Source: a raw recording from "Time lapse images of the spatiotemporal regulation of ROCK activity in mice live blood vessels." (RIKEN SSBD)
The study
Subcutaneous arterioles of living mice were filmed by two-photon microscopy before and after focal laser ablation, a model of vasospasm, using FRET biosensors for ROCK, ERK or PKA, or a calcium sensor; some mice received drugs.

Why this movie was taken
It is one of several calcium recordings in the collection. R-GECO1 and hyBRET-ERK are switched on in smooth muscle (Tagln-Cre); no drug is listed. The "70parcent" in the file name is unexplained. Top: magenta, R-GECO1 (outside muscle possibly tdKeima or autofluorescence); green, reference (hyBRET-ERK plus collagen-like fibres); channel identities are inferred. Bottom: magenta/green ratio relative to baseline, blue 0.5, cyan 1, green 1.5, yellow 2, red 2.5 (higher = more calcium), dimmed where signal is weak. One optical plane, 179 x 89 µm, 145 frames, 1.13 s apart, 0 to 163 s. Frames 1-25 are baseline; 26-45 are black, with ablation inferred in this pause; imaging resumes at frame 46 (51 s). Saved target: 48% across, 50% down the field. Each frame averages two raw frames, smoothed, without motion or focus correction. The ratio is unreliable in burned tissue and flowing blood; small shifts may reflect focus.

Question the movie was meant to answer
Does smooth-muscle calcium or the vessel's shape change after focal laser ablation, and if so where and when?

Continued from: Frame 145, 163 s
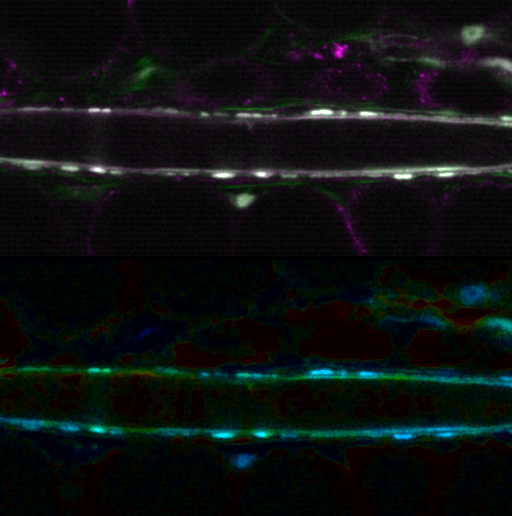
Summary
Hoop-like smooth muscle sets this arteriole's width: in arterioles generally, calcium activates myosin, while phosphatase activity sets how much force a given calcium level produces. From 0 to 27 s the muscle held nearly steady tone around a 12 µm lumen. When imaging resumed at 51 s, the whole visible segment was constricted, to 4-5 µm at the target and 2-4 µm elsewhere. The muscle R-GECO1 ratio averaged about 1.6, against 1.0 before, and reached about 2 in the lining just downfield of the target. The ratio then eased steadily while the vessel stayed tight to about 67 s. From about 68 s it reopened, downfield first, with nearly half of the calcium rise gone. At the injury the long luminal cell broke up, its fragments lingered in nearly still blood, and forward flow returned at 77 s. The lumen passed its resting size at about 105 s and reached about 15-18 µm by 163 s. From about 86 s, a probable platelet thrombus repeatedly grew and broke away at the injured lining.

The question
The movie answers partly. Both calcium and shape change. Compared with 0-27 s, the first frames at 51 s show narrowing along the whole field. Muscle ratios are up from about 0.9-1.3 to mostly 1.2-1.8, the largest rise being on the injured wall at and just downfield of the target. Reopening starts at 68-70 s away from the injury, the target lags (to about 93 s), and the lumen then overshoots. The muscle ratio falls to about 1.2 by 93 s and 1.04 by 163 s, close to rest.

The black pause hides the onset, so we cannot tell whether calcium preceded shortening or how the response spread. Burned tissue, saturation and focus limit ratios near the target. Three sibling recordings also resume constricted with raised ratios, then at least partly recover, so the response repeats, but without an unablated control none proves cause.

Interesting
1. The lesion repeatedly grows and sheds a mass, with losses at about 91, 103, 116, 126 and 156 s and smaller ones between, without renewed constriction. Platelet recruitment may compete with flow drag. The cycling is clear; platelet identity is only probable. Labelled anti-GPIb, or platelet depletion, would test it.

2. Tone separates from calcium: the vessel passes its resting width while the muscle ratio is still about 14% above rest, and ends wider with the ratio near rest. Reduced calcium sensitivity, flow-induced nitric oxide or a stretched wall could explain this. I am confident of the widening, less of the mechanism, because the ratio could be biased by bleaching, although it did not drift over the 27 s baseline. ROCK FRET in the same protocol, nitric oxide synthase blockade and measured flow would separate these.

3. The long luminal cell at the target survives the pause as a bright, bent ridge. It buds a round body from 58 s, then loses both sensor signals between about 63 and 82 s, and the clot later anchors there. Delayed rupture of an injured cell, exposing a thrombogenic surface, fits better than instant bleaching by the laser. Moderately sure; focus could contribute. Its endothelial position is also puzzling, since in mouse hearts SM22α (Tagln) Cre marked muscle and some blood cells but not endothelium (PMC9263136). CD31 staining, a death dye and focal stacks would identify its type and fate.

